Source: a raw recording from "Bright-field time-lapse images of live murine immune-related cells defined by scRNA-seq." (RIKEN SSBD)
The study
The depositors filmed single live mouse cells in bright field, then isolated each with an automated cell picker and profiled it by single-cell RNA sequencing, which gave its type. One set covers three cell lines (T cell, leukemia, hematopoietic progenitor); the other covers primary blood CD4+ T, CD8+ T and B cells.

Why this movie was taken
It is one of many recordings in a collection linking label-free images to sequenced cell type, not chosen for an event. The cell was assigned to the leukemia line; the three lines were apparently imaged as a mixture (inferred from the file name). Greyscale transmitted light, Nikon Ti2-E inverted microscope, 20x objective, one focal plane; brightness is optical contrast and depends on focus, not a reporter. 30 frames, 1 min apart, 0 to 29 min. The field is a 32 x 32 µm crop, enlarged 4x to 400 x 400 pixels (0.08 µm per pixel), with one fixed contrast and no averaging. The crop appears re-centred on the cell each frame, so travel cannot be read and neighbours or debris may shift. Any other cell in view is of unknown type. No treatment, stimulus or control is recorded; medium, temperature and substrate are unknown.

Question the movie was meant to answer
No specific question is recorded for this movie; what can be seen of this cell's outline, shape and internal texture, and do they change over 29 min?

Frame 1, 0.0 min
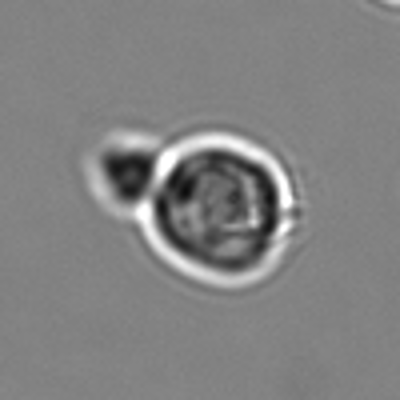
The leukemia-line cell is a blood-lineage cell that grows unattached, so cortical tension, from actin and myosin beneath the membrane, normally holds it near-spherical. When the cortex weakens locally or detaches from the membrane, cytoplasmic pressure can push out a bleb; when actin polymerises locally, the cell can extend a protrusion. Nothing is labelled or stimulated here. Contrast comes from refractive-index differences and focus, so the movie can show how steady the outline and interior are over half an hour, while the cell's identity comes from its later transcriptome.

At the start the cell is rounded, about 10 µm across, with a sharp edge that is broken only by small notches and points on the side away from a lobe 4–5 µm wide. These are probably small ruffles or folds, so the surface is already uneven there; an otherwise intact edge does not prove viability. The interior is heterogeneous: a large, greyer central region is probably the nucleus, and a small dark spot within it could be a nucleolus. Angular bright lines bound this region, but one runs toward the notched edge, so they could be surface folds or an indented nuclear envelope. A denser granule or vesicle cluster lies in the cytoplasm on the lobe's side. The lobe abuts the cell, and its blurred edge places it at a different height. It could be a bleb, a uropod-like tail, or a separate small cell or fragment stuck to the surface; whether it changes shape or is retracted should help decide. No condensed chromosomes or cleavage furrow are evident, so I see no sign of division.

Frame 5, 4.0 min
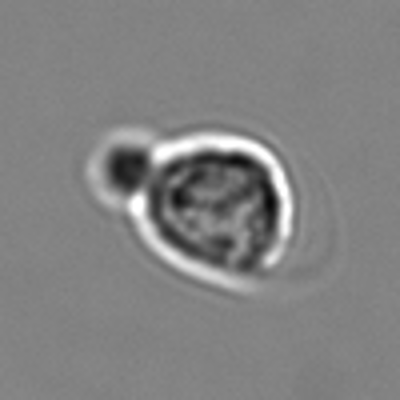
The leukemia-line cell is actively remodelling its surface and looks polarised: it repeatedly pushes out thin protrusions on the side opposite the lobe. A ruffled extension emerges at 1 min where the edge was already notched, and gives way to a faint, fan-like veil at 2 min. Little of it remains at 3 min, and by 4 min a new smooth veil reaches about 4 µm beyond the body, shifted along the edge. Such thin, organelle-poor sheets are probably lamellipodia driven by branched actin polymerisation, although broad blebs filled with clear cytoplasm could look similar at one frame per minute.

The lobe persists at the opposite pole, and at 3 min a tapered neck seems to join it to the body. This favours a uropod-like rear, probably held by actomyosin contraction, over a bleb, but an attached fragment remains possible. The angular lines seen at 0 min are gone by 1 min, and similar ones appear near the margin at 3 min, so they were more likely membrane folds or ruffles than a nuclear envelope.

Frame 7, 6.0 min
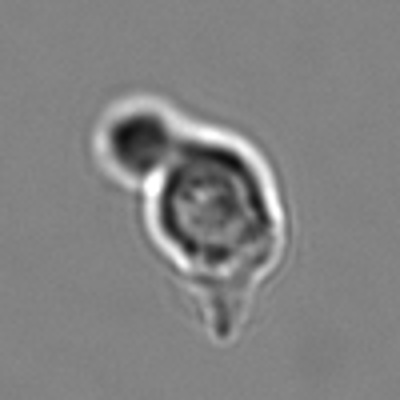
The leukemia-line cell turns its front over these two minutes, replacing a smooth sheet with a ribbed and then a narrow protrusion. At 5 min the body is elongated, and thick ridges run outward through a faint surrounding veil. By 6 min most of the broad front is gone, leaving a crumpled patch on its flank, and a tapered extension about 5 µm long, with a dense central rib, points roughly 50° away from the 5 min front. The lobe swings only about 10° in the same sense, so most of this turn is a change of protrusion site rather than rotation of the cell. Ribs and tapering fit actin-driven extension better than pressure-driven blebbing. The ridges are probably membrane folds or bundled actin, and the narrow front could be either new growth or what remains of a collapsing sheet.

The lobe's dark core widens from about 4 to 5 µm, and its outline now runs smoothly into the body on one side. This strengthens the case for a uropod-like rear receiving cytoplasm, although focus could exaggerate its growth. A rounded, mottled region, probably the nucleus, stays in the body, while the protrusion looks comparatively organelle-poor.

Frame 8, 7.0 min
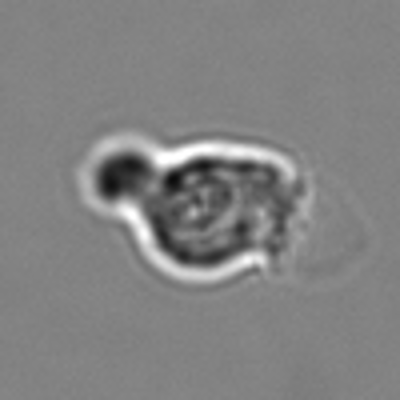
The leukemia-line cell swaps its narrow protrusion for a broad, very thin sheet and realigns its front opposite the lobe. The ribbed extension is gone, and within one minute a faint fan about 9 µm wide reaches roughly 6 µm beyond the body, about 75° from the old tip. The lobe swings about 20° in the same sense, so pivoting of the cell probably accounts for part of this turn, and a new protrusion site for the rest. The sheet barely refracts light, so it is probably a flattened lamellipodium driven by branched actin; a rounded bleb that large should show stronger contrast. Dark granules or small folds stop in a ragged band at its base, as expected if a dense actin mesh excludes organelles.

The body lengthens to about 13 µm, with the probable nucleus toward the rear and granular cytoplasm ahead of it. The lobe returns to just over 4 µm wide, but the cleft beside it flattens and a grey bridge now joins it to the body. This further supports a uropod-like rear, though contact with a separate fragment is not excluded. The cell therefore looks polarised for crawling, but re-centring hides any travel.

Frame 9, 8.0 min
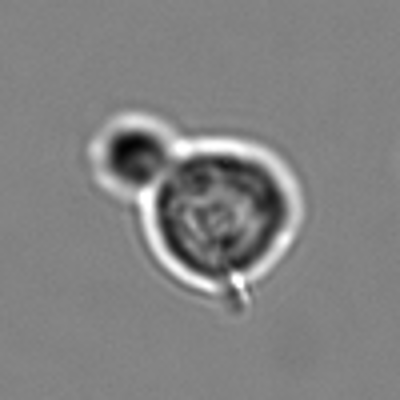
The leukemia-line cell abandons its broad front and rounds up, so its polarity is fragile. Within one minute the sheet reaching about 6 µm disappears, the body shortens from roughly 13 to 10 µm, and a smooth edge closes around most of it. The sheet's actin probably disassembled or was pulled back while cortical actomyosin tension restored the near-spherical shape; weak attachment to the substrate would make this easier, but adhesion is not visible. A stubby projection about 2 µm long remains, about 70° from the fan's axis in the image. Measured from the lobe, it lies almost exactly where the narrow 6 min extension stood, so the cell may be reusing that flank site, although a folded remnant of the sheet's flank is also possible.

The lobe does not retract with the front. It stays just over 4 µm across but becomes rounder, with clefts on both sides and a pale band at the junction. This could be a constricted uropod neck or the contact with an attached fragment or small cell. The sharper boundary alone does not decide, because in another recording of this line a tail that is plainly continuous with the cell also looks cut off when the body rounds. The mottled interior is now more centred, as expected from rounding.

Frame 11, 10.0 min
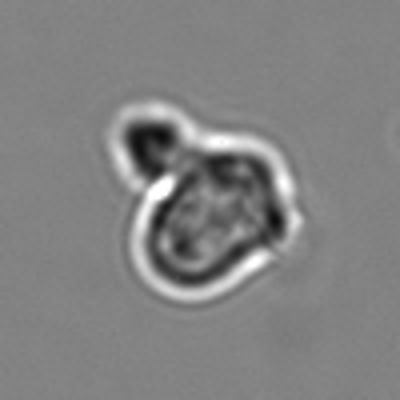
The leukemia-line cell rounds up almost completely and then breaks symmetry again, so its rounding was a pause between fronts. At 9 min the body is nearly circular, as expected when cortical tension dominates. The stubby projection has lengthened from about 2 to 3 µm, which favours active extension over a passive remnant. By 10 min it is gone, and a short pointed corner has appeared roughly 80° away, with a very faint border about 3 µm beyond it. The lobe turns slightly in the opposite sense, so rotation of the cell cannot explain the shift. The border is probably a new thin lamellipodium, driven by locally restarted actin polymerisation. The flank beside it flattens while the neighbouring side bulges, suggesting uneven cortical tension that displaces cytoplasm.

The lobe deforms too: its dark core turns from round to wedge-shaped, and a grey bridge reopens toward the body. This supports a uropod-like rear, although an adhering fragment or small cell pulled by the body could look similar.

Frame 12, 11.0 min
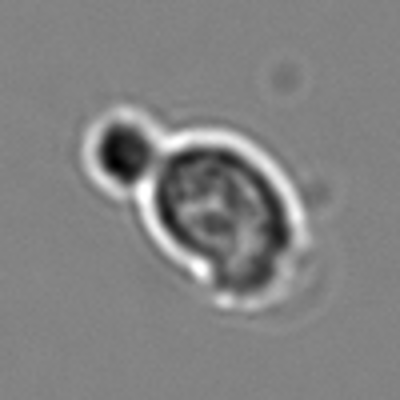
The leukemia-line cell moves its new front further round its edge, elongating and shifting cytoplasm into it. The body becomes an oval about 13 µm long by 9 µm wide. The pointed corner and flattened flank give way to a blunt, greyer bulge, and a faint curved border lies roughly 3–4 µm beyond it. A faint border was also present at 10 min, but the sheet's centre has since moved about 35° in the image and some 50° relative to the lobe, so it has spread or restarted along the edge rather than stayed in place. The bulge stands where no sheet was visible a minute earlier; branched actin at the sheet and cortical contraction behind it probably acted together, but their order is not resolved. The smooth, strongly refracting edge is interrupted only here, probably because the cell thins into the sheet.

The front again lies within about 20° of the point opposite the lobe, close to the 7 min arrangement, which hints at a favoured axis without establishing one. The lobe's core, though, has rounded to just under 5 µm and the junction has narrowed again. Contraction of a uropod neck could do this, but so could an attached fragment or small cell, so its identity stays open.

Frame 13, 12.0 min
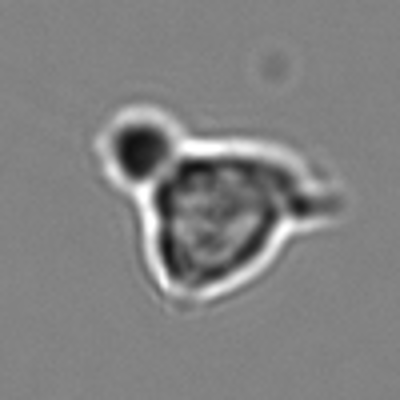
The leukemia-line cell loses the front it had pushed cytoplasm into and becomes three-cornered, so that polarity lasted only about a minute. Within one minute the blunt bulge and the faint sheet beyond it disappear, and a smooth, refractile edge closes over most of that region. A narrow, dense projection about 4 µm long appears roughly 60° away, while a blunt corner forms on the other side of the old front. The cell probably lost branched actin at the broad front while polymerisation restarted on its flank; a gathered remnant of the sheet is also possible.

The flanks between the corners are nearly straight or slightly concave, as expected if the cortex is under tension between protruding or attached points, though adhesion is not visible. The probable nucleus stays in the body. The lobe keeps its size, but its edge flows more smoothly into the body, fitting a uropod or a tightly stuck fragment.

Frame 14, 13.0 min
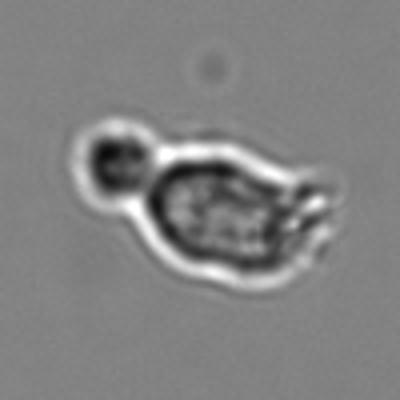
The leukemia-line cell widens its flank projection into a broad, ruffled front and repolarises along one axis. In one minute the narrow projection gives way to a ragged margin about 6 µm wide in the same region. Several oblique ridges extend about 3–4 µm beyond the body, and the smooth refractile edge breaks up only there. Spreading from this site makes new growth likelier than the gathered remnant I considered at 12 min. Branched actin is probably pushing out a sheet whose membrane folds into ruffles, perhaps because it adheres poorly.

The blunt corner disappears and the body becomes an oval, as expected if the cortex reels in the competing side. The front now lies nearer the point opposite the lobe, so some preference for this axis remains possible.

The lobe keeps its size but shows paler, uneven texture inside, and grey material joins it to the body across a waist. This fits cytoplasm in a uropod, though a focus shift could reveal the texture, and a small attached cell would have its own contents.

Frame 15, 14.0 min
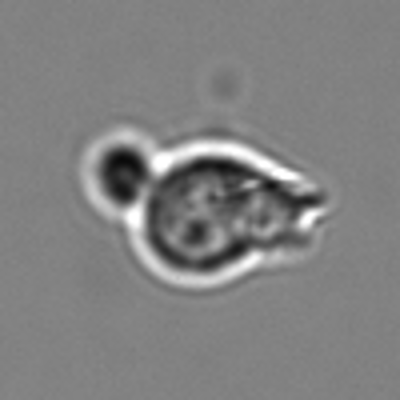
The leukemia-line cell keeps its front in place for a second minute, unlike the fronts lost at 8 and 12 min, and reshapes around it. The rear of the body rounds to about 9 µm across. The front half narrows to a 5–6 µm extension, with a shallow indentation on one flank where they meet. Mottled, granular material now fills the base of this extension, so cytoplasm has probably moved in behind the ruffles, pushed by cortical contraction further back. The oblique ridges give way to two denser prongs at the tip, probably actin-rich folds gathered from the broader ruffle.

A dark spot about 1.5 µm wide appears in a paler zone in the rear of the body. It could be a nucleolus, placing the nucleus behind the indentation, but a granule or a change of focus could look the same.

The lobe's core narrows to about 3.5 µm, and bright clefts sharpen on both sides of its junction. This fits a pinched uropod neck or an attached fragment or small cell.

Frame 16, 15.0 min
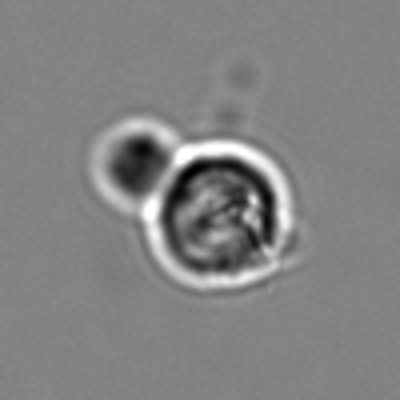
The leukemia-line cell pulls in the front it had held for two minutes and rounds up again, so its polarity is still short-lived. Within one minute the 5–6 µm extension and its two prongs disappear, the indentation smooths out, and the body becomes a near-circle about 9–10 µm across. Cortical actomyosin tension probably drew the front's cytoplasm back as its actin support was lost. Sharp bright and dark lines now cross the front half and run to a small corner in the edge, probably surface folds holding membrane left over from retraction. A faint border 1–2 µm beyond this corner, almost opposite the lobe, could be a sheet remnant or a new lamellipodium.

The dark spot I tentatively called a nucleolus is no longer recognisable, which weakens that reading, although rotation or focus could hide it.

The lobe's core widens to about 4–5 µm and meets the body along a flattened, paler boundary. As at 8 min, it looks more separate when the body rounds. A rounding body would sharpen the boundary of either a uropod or an adherent small cell or fragment, so the appearance favours neither.

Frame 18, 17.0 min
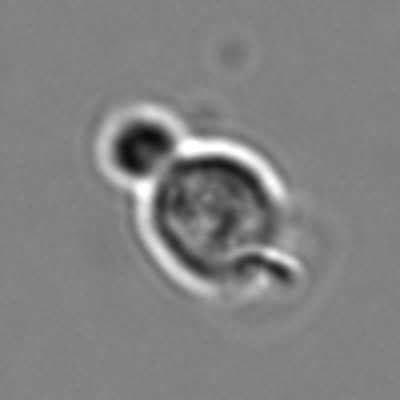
The leukemia-line cell tests a side front, drops it and then spreads a broad sheet opposite the lobe. At 16 min the earlier corner and faint border are gone, so that border was probably a remnant or an aborted front. A small knob and a thin spike, each 2–3 µm long, appear on the flank instead. By 17 min both have vanished and a faint fan about 12 µm wide, the broadest sheet so far, extends several micrometres from the body, 45–75° away. This is probably a lamellipodium driven by branched actin, and the dense curved rib about 5 µm long within it is probably a membrane fold or bundled actin. The refractile edge opens only at the fan, and the body becomes oval.

With 7 and 11 min, this recurrence restores some weight to a favoured axis, although each front has been brief. The lobe stays about 4–5 µm wide behind a pale boundary as the body reshapes, fitting a persistent uropod or an attached small cell or fragment.

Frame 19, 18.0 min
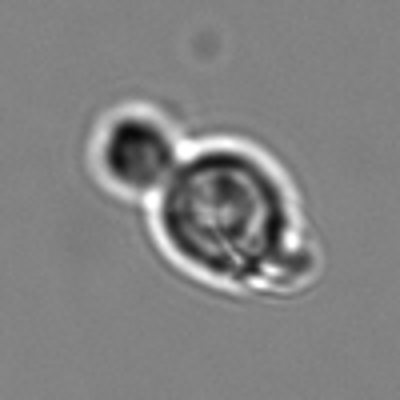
The leukemia-line cell draws its broad front back into a compact, folded protrusion but keeps it on the same axis, so this front is contracting rather than turning. Within one minute the faint fan and its curved rib give way to a stub about 4 µm wide, reaching 2–3 µm beyond the body. Dense patches and bright creases at its base are probably sheet membrane gathered into folds as branched actin disassembles and cortical actomyosin pulls inward. A straight line about 4 µm long runs from these creases across the body, probably a surface fold like those seen during the 15 min retraction. The refractile edge closes again along both flanks.

A pale arc now bounds a mottled, rounded region in the body, probably the nucleus, although a focus shift could have revealed it.

The lobe's core widens slightly, to about 5 µm, and looks paler and more textured. Cytoplasm pushed rearward into a uropod could do this, but so could focus, and the sharp clefts at the junction still allow an attached small cell or fragment.

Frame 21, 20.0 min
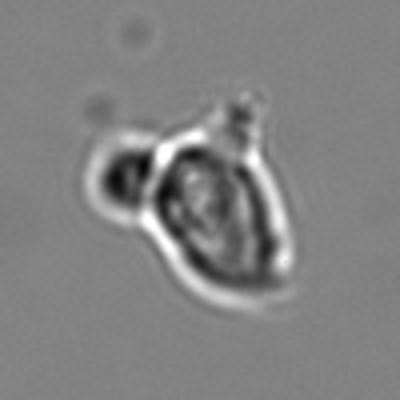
The leukemia-line cell abandons its contracting front and moves protrusion around its flank, weakening the favoured axis I partly restored at 17 min. By 19 min the folded stub is gone, the body has rounded, and a small knob marks one end of a flattened side about 50° away. A faint, narrow sheet still borders this side back toward the old front, so protrusion seems to slide along the edge rather than jump. By 20 min the knob and sheet are gone, and a rough extension about 5 µm long, with dense patches inside a faint veil, projects some 65° further round, toward the lobe's side. Branched actin probably collapses at each site and restarts beside it, although rolling of the cell could contribute.

The body stretches to about 13 by 8 µm, and its mottled interior lengthens too, suggesting that the probable nucleus and cytoplasm deform together. Opposite the extension, a blunt corner with a faint border could be a trailing end or a second, weaker front.

The lobe now lies on the flank of this new axis, and a grey bridge at 19 min gives way to a flat, bright boundary. An attached small cell or fragment would fit, but so would a fixed uropod: in another recording of this line the front also bends well away from the axis of a tail that keeps its place.

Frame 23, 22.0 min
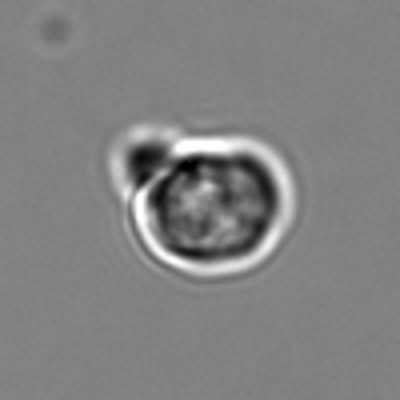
The leukemia-line cell withdraws both ends of its stretched shape and returns to a compact, front-free state. By 21 min the 5 µm extension and the opposite corner are gone, leaving a smooth oval with only a small dense notch and knob on the flank facing away from the lobe. Cortical actomyosin tension probably pulled both ends in, and the notch may be a fold of surplus membrane or an aborted protrusion. By 22 min it too is gone, and a refractile edge encloses a body about 10 by 9 µm. The mottled interior rounds up with it, so the probable nucleus seems to recover its shape easily. A flattened side and dense marginal patch beside the lobe could be another fold.

The lobe's visible core shrinks to about 3–4 µm as the body's edge runs across its base. This looks like overlap at different heights. A uropod lifted above or below the body could be overlapped in this way as readily as an attached small cell or fragment, and partial withdrawal of a uropod could also shrink it.

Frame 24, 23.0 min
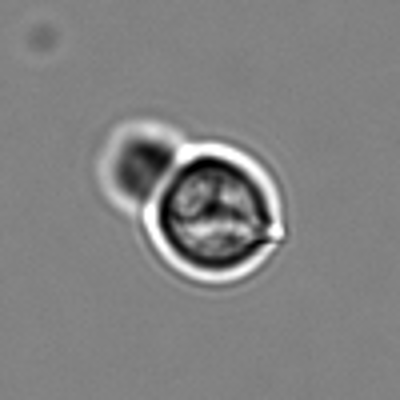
The leukemia-line cell tightens into a near-circle about 9 µm across while its surface gathers into one small point almost opposite the lobe. Rounding from the 22 min oval fits cortical actomyosin tension dominating again. The tip reaches only about 1 µm, is strongly refractile and has no visible veil around it, so it is probably a puckered membrane fold or retraction remnant. A newly starting actin protrusion could look the same, and whether it spreads should help decide.

Dark lines now meet near the body's centre, and one runs toward the tip. They could be surface folds converging on the pucker, as at 15 min, or clefts in an indented nucleus, although rotation or focus could also reveal them.

The lobe's core returns to about 4–5 µm behind a continuous pale boundary. Its 22 min shrinkage was therefore probably overlap with the body rather than loss of material. Overlap and a sharp boundary beside a tightly rounded body fit both a uropod and an attached small cell or fragment.

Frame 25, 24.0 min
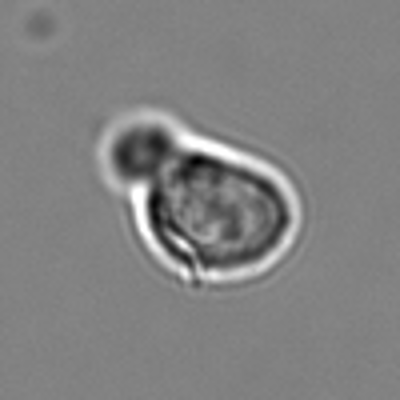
The leukemia-line cell relaxes from its near-circle into a smooth oval about 11–12 µm long by 9 µm wide, moving its surface fold to another flank. The small tip has gone and no sheet replaces it, so it was more likely a pucker than a starting lamellipodium. The body now bulges bluntly on that side, however, as if cytoplasm were pushed toward a softer part of the cortex. A sharp crease about 4 µm long ends in a notch roughly 90° from the old tip, probably surplus membrane buckling inward, although rolling could have carried the old fold there.

The dark lines meeting centrally vanish and leave finely mottled texture, favouring transient surface folds over lasting nuclear clefts, though focus could also hide them.

The lobe stays about 4–5 µm wide with a paler centre. A grey bridge replaces the pale boundary, and one body flank runs straight toward it, reviving the uropod reading, but a small attached cell or fragment remains possible.

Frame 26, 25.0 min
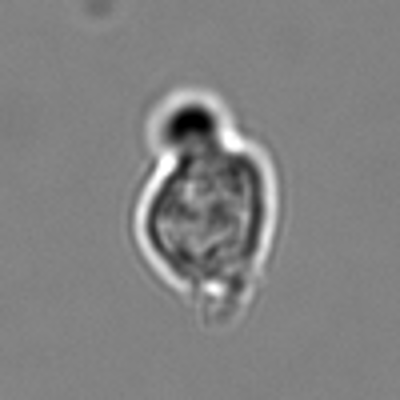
The leukemia-line cell ends its front-free rounding by pushing out a new front almost exactly opposite the lobe. Within one minute the crease and notch vanish, and a folded veil about 5 µm wide extends roughly 3–4 µm beyond the body. The refractile edge breaks up only there. Branched actin probably drives this sheet, and membrane stored in the crease may have unfolded to supply it. Dense patches and a V-shaped line at its base are probably folds or granular cytoplasm gathering behind the front.

The lobe's direction from the body turns by about 45°, so the whole cell may have pivoted. The front arises within about 30° of the 24 min bulge when measured from the lobe, which fits a softer cortical region becoming the front.

A textured neck about 3 µm wide, flanked by concave shoulders, now joins the lobe and body, strengthening the uropod reading. The lobe's much darker, more compact core could reflect cytoplasmic redistribution, but tilt or a height change is as likely, and an attached small cell or fragment remains possible.

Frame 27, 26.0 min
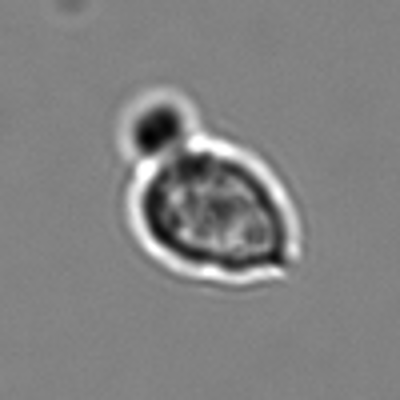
The leukemia-line cell draws in its new front within a minute and becomes a teardrop about 12 µm long by 8–9 µm wide. The folded veil is gone, and a continuous, strongly refractile edge now converges on one sharp corner. Branched actin probably collapsed while cortical actomyosin gathered the sheet's membrane into this point. Shallow waves along the adjoining flank are probably surplus surface buckling as it retracts.

The corner lies nearly opposite the lobe, as the veil did. The lobe swings back by about 20°, while the corner lies about 45° from the veil's old direction in the same sense. Whole-cell pivoting can therefore explain only about half of the shift; the front also gathered toward one side as it shrank. Some earlier apparent shifts of front may likewise combine rotation with real movement along the edge.

The textured neck gives way to a pale band, and a dense patch 2–3 µm wide sits just inside the body beside it. It could be neck cytoplasm drawn inward, or the granule cluster seen near the lobe at 0 min. The lobe's core now shows two dark centres, which may be its own contents or a focus effect, so it remains either a uropod or an attached small cell or fragment.

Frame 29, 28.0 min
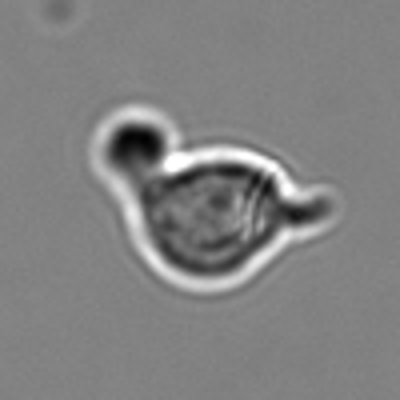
The leukemia-line cell restarts protrusion near its retraction point, then exchanges a thin sheet for a narrow, dense arm. By 27 min the corner has given way to a 3 µm rib within a faint veil opposite the lobe, probably a branched-actin lamellipodium with a bundle or fold. The body stretches to about 13 µm. By 28 min the veil is gone and a curved arm about 4 µm long extends from a sharply tapered body. The arm turns about 60° but the lobe only 15–20°, so pivoting alone cannot account for the new direction. It may be a gathered sheet or a new pseudopod.

The body shortens to about 11 µm, and sharp lines cross it behind the arm, probably surplus surface buckling as the cortex contracts. A dark spot in the smoother probable nucleus could be a nucleolus.

The lobe's pale boundary at 27 min gives way to a grey bridge, with one flank flowing smoothly into the body. This favours a uropod again, but an attached cell or fragment remains possible.

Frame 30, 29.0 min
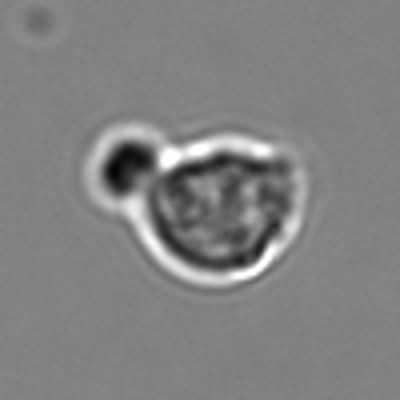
The leukemia-line cell draws in its narrow arm but keeps a front at that site, broadening it into a low cap. The 4 µm arm is gone, and a blunt margin about 7 µm wide now carries a faint rim only 1–2 µm beyond dark, granular patches; the refractile edge weakens mainly there. The arm's cytoplasm probably flowed back into the body while branched actin spread along a shallow lamellipodium, although a collapsed remnant could look similar. The front and lobe both turn by roughly 10–20° in the same sense, so slight pivoting accounts for most of the apparent shift.

The lines behind the arm vanish as the body widens, supporting transient surface folds. Coarser mottling hides the possible nucleolus, so that identification remains weak.

The lobe stays about 4 µm wide, but a cleft now interrupts its smooth flank, leaving a narrow grey contact. Its persistence through every shape change fits a stable uropod or an adherent small cell or fragment; the movie ends without separating them.

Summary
This leukemia-line cell alternates between two states: rounding, probably dominated by cortical actomyosin tension, and brief polarised protrusion, probably driven by local branched actin. It spread thin sheets at 2, 4–5, 7, 10–11, 17, 25 and 27 min, mostly on the side away from its lobe. Sheets usually collapsed, shifted along the edge or contracted into folds within about a minute; the ruffled 13–14 min front held its place for two frames, with granular cytoplasm moving in behind it. The cell also made narrower projections toward its flanks at 6, 8–9, 12, 16, 19–20 and 28 min. It rounded at 8–9, 15–16 and 22–23 min, and creases or a pucker that probably held surplus membrane marked the 15 and 23 min roundings. It ended at 29 min with a low, broad front. The lobe, 4–5 µm wide, persisted throughout, as either a uropod-like rear or an adherent small cell or fragment. Such cycling could let a weakly attached cell explore its surroundings, but re-centring hides any migration.

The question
The movie answers this partly. Outline and shape clearly change: the cell is rounded at 0, 15 and 23 min, angular at 10 and 12 min, about 13 µm long at 5, 7, 11, 20 and 27 min, and broad-fronted at 29 min. Internal texture also changes, from angular lines (0 min) through crossing folds (15 min) and centrally meeting lines (23 min) to coarse mottling (29 min), but focus and rotation can alter it too. A nucleus is only probable, and no nucleolus could be followed. No division or lasting loss of the cell's edge was seen. Three other recordings of the leukemia line show that this behaviour is not uniform: two cells (plate14_52, plate15_72) keep a tail through repeated changes of front, while a third (plate10_81) stays mostly round with small, brief ruffles and no tail. A progenitor-line cell (plate11_1) also carries knobs on narrow necks, so a lobe does not mark the leukemia line.

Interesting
First, the lobe survives every rounding, so it is unlikely to be an ordinary short-lived bleb. The two tailed leukemia cells make a uropod more plausible: their tails are plainly continuous with the body, yet one looks cut off whenever the body rounds, as this lobe does. Some human leukemia cells are known to polarise spontaneously with a uropod [PMC7010256]. But those tails trail thin threads, and none is visible here, and this lobe is rounder. I lean modestly toward a uropod; an attached cell could contaminate the transcriptome if picked along with this one. A membrane dye, DNA stain and z-stacks would test continuity and contents.

Second, most broad sheets formed within about 20° of the point opposite the lobe (30–40° at 2 and 10 min), whereas narrow projections mostly lay 30–60° off it, and about 100° off at 20 min. The lobe might mark or mechanically bias the rear; in T cells a stable uropod helps set the axis of migration [PMC2808253]. My confidence is moderate for the pattern and low for the cause, because this is one cell and it pivots. Tracking front angles in many cells with and without lobes, using an F-actin reporter, would test this.

Third, creases accompany retraction (15, 18, 28 min) and the 24 min crease vanishes as a veil forms at 25 min. Folds may store membrane for the next front; my confidence is moderate for folding, low for reuse. Fast three-dimensional membrane imaging, with myosin or Arp2/3 inhibition, would test both steps.

